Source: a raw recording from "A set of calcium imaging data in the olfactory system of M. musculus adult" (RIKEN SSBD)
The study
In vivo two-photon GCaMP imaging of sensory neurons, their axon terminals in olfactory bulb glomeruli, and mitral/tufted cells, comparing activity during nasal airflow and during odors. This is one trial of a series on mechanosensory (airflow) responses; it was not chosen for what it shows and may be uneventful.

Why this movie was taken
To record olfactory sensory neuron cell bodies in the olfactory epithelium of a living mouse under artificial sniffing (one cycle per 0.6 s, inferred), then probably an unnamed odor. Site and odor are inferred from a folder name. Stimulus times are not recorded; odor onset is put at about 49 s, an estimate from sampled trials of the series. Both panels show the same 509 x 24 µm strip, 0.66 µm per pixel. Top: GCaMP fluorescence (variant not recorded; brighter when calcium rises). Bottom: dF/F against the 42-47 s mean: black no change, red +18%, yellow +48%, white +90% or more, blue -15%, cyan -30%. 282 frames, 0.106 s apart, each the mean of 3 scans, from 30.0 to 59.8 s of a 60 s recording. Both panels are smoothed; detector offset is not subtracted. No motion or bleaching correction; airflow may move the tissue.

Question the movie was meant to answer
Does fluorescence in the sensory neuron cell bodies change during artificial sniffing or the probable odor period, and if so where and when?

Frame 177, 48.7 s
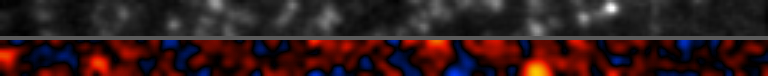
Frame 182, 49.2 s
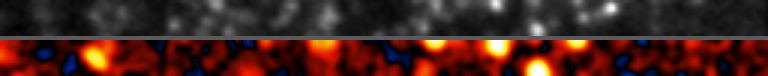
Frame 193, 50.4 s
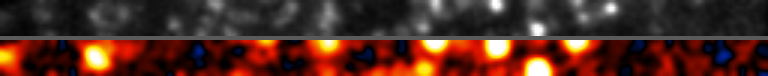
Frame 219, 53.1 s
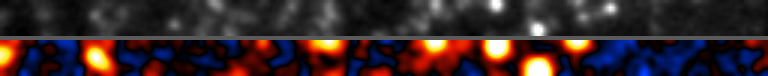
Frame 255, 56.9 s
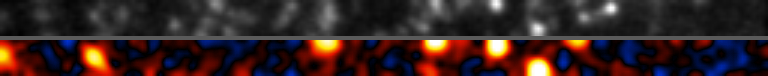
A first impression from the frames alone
A weak responder waxes and wanes with the sniff far more than the tissue pulse. This soma looks high (about 30-50%) at 50.4, 51.2, 54.6, 57.1 and 58.8 s, times near or just after the tissue peak. It looks lower (about 10-25%) at 52.1, 53.1, 55.5 and 58.0 s, near or just before the trough. The swing is roughly 15-20%, against about 2% either side of the mean for the tissue, and is not obvious at this spot before 48 s. A weakly driven neuron may fire once per sniff and partly unload calcium between sniffs. Airflow might then time odor firing without driving the cell alone. The cell lies at the edge and is dim, so movement and noise could contribute.

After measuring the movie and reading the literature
Weak responder's sniff pulse existed before the odor
A dim smell neuron in a mouse's nose brightens and dims with every artificial sniff after the probable odor arrives, but it did so beforehand with the same timing, and its later swing is only as large as its extra brightness predicts.

No calcium-insensitive channel, airflow trace or odor-free control exists, so what causes the sniff pulse cannot be tested here. What can be tested is whether a weakly responding olfactory sensory neuron gains an odor-specific swing. It does not, within the sensitivity reached.

The soma is at x 423, y 27; its dF/F matches the reader's pattern of high and low times. The rhythm is real, with a period of 0.5996 s, and the swing in the odor period is about 14% peak to peak. But before the odor the same spot already swings by about 9%. The reader was right that it pulses more than tissue: its relative pre-odor pulse exceeds all 22 non-responding somata counted. The reader was wrong that this begins with odor.

The decisive test was the reader's own. In four trials of the same field, the pulse grows 1.44-fold (1.26-1.66) while brightness grows 1.33-fold, or 1.25-fold with the full display offset; phase changes by 1° (-6 to 7°). Excess over scaling is 0.7±1.8 in phase and 0.3±1.4 in quadrature, against a pulse of about 30, and is significant in 0 of 4 trials. Synthetic once-per-sniff transients of 5% of brightness, added to the same traces at four lags, were all detected; 3% was marginal. A component smaller than that, or one exactly copying the pulse's timing, is not excluded.

Several measurements lean the other way. The pulse ratio sits above the brightness ratio, and its interval just excludes the lowest scaling limit. A sideways-shift-plus-gain model explains only about a third of the local pre-odor pattern. Two other responders, x 328 and x 435, clearly exceed scaling, and x 577 is borderline. Conversely, most non-responders' pulses also grow slightly after onset, 4 of 22 with z above 2, so a slightly larger general pulse would absorb any small excess here. Background subtraction turns the excess to zero or negative.

I read the swing as a pre-existing sniff-locked pulse multiplied by a brighter cell. That it is movement or defocus is inferred from near-synchrony across the strip, patchiness and inverted pulses at 3 of 41 somata; airflow-driven calcium in the pre-odor pulse remains possible. Averaging and blurring act equally before and after, so they do not create the rhythm, although blur or spill-over from x 435 could inflate an excess.

The likely source paper (Iwata et al. 2017) could not be read; the record itself warns of airflow movement. The nearest opened paper, PMC9354957, already describes somatic responses locked to individual respiration cycles. Nothing biological is left as new: only a caution, from one cell in four trials, that a responder's dF/F swing must be scaled against its own pre-odor pulse.

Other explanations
1. Odor-driven firing once per sniff with partial calcium unloading. For: central ratio slightly above scaling in the main trial. Against: 0 of 4 trials significant, no added component in quadrature, synthetic 5% swings detectable. As a small addition about 6%; as the main cause under 2%. A purely sinusoidal component timed exactly to the pulse could hide inside the scaling uncertainty.

2. The pre-odor pulse is itself airflow-driven calcium. For: sniff-locked signals without odor are known in axon terminals of these neurons (PMC7378796); this soma's relative pulse is unusually large. Against: the pulse is near-synchronous in most of the 41 somata and also in background, and 3 of 41 (x 103, 379, 463) are inverted, as movement would give. About 10%, not testable here. It would still contradict a swing that begins with odor.

3. Noise and frame selection. Not for the rhythm (over 10 standard errors). Hand-picked frames on a decaying response do inflate the 15-20% contrasts.

4. Spill-over from the responder at x 435, about 16-18 µm away, which pulses in phase. It could add to any excess at this cell; not separated quantitatively.

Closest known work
Nearest: PMC9354957 (passages opened), in vivo imaging of single sensory-neuron somata in mouse. Same: somatic responses in awake mice locked to individual respiration cycles. Differs: natural breathing, motion compensation applied, no test against a pre-odor pulse in the passages read. What is left as new here: nothing biological, only a scaling check.

PMC7378796 (passages opened): sniff-locked GCaMP6f signals in sensory-neuron terminals without odor. Differs: bulb terminals, not somata.

PMC7335155 (passages opened): somata imaged in freely breathing mice, diverse stable kinetics; subject is mixture antagonism.

PMC6597857 (search result only): inhalation-linked dynamics under artificial inhalation in the bulb.

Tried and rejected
Soma at (461, 2): values do not fit; pulse weak, inverted, no clear change (ratio 1.19, 0.39-2.44).

Shift-plus-gain model: too poor locally to claim a movement, and it underpredicts x 328, 435 and 577.

Reference to a few chosen non-responders: replaced by a count of all detected somata, because the chosen ones overstated the typical pulse and understated small post-onset changes. Among 22 non-responders, 4 have in-phase changes with z above 2; in quadrature 4 of 41 somata exceed |z| 2, so quadrature changes are few but not absent.

Processing: 3-scan averaging only slightly damps a 0.6 s rhythm, equally before and after. The 3 µm dF/F blur can mix neighbours and the colour map saturates, so the lightly smoothed, gamma-inverted grayscale was used. Its offset (about 0.071) makes brightness ratios uncertain (1.25-1.33; 1.38-1.59 if local background of 0.03-0.10 is removed). Background removal of 0.10 gives a deficit of -4.2±2.0, not an excess.

The two brightest responders (x 496, 538) fall below scaling (z -2.8, -3.3), where the gray display is near its ceiling; not interpreted.

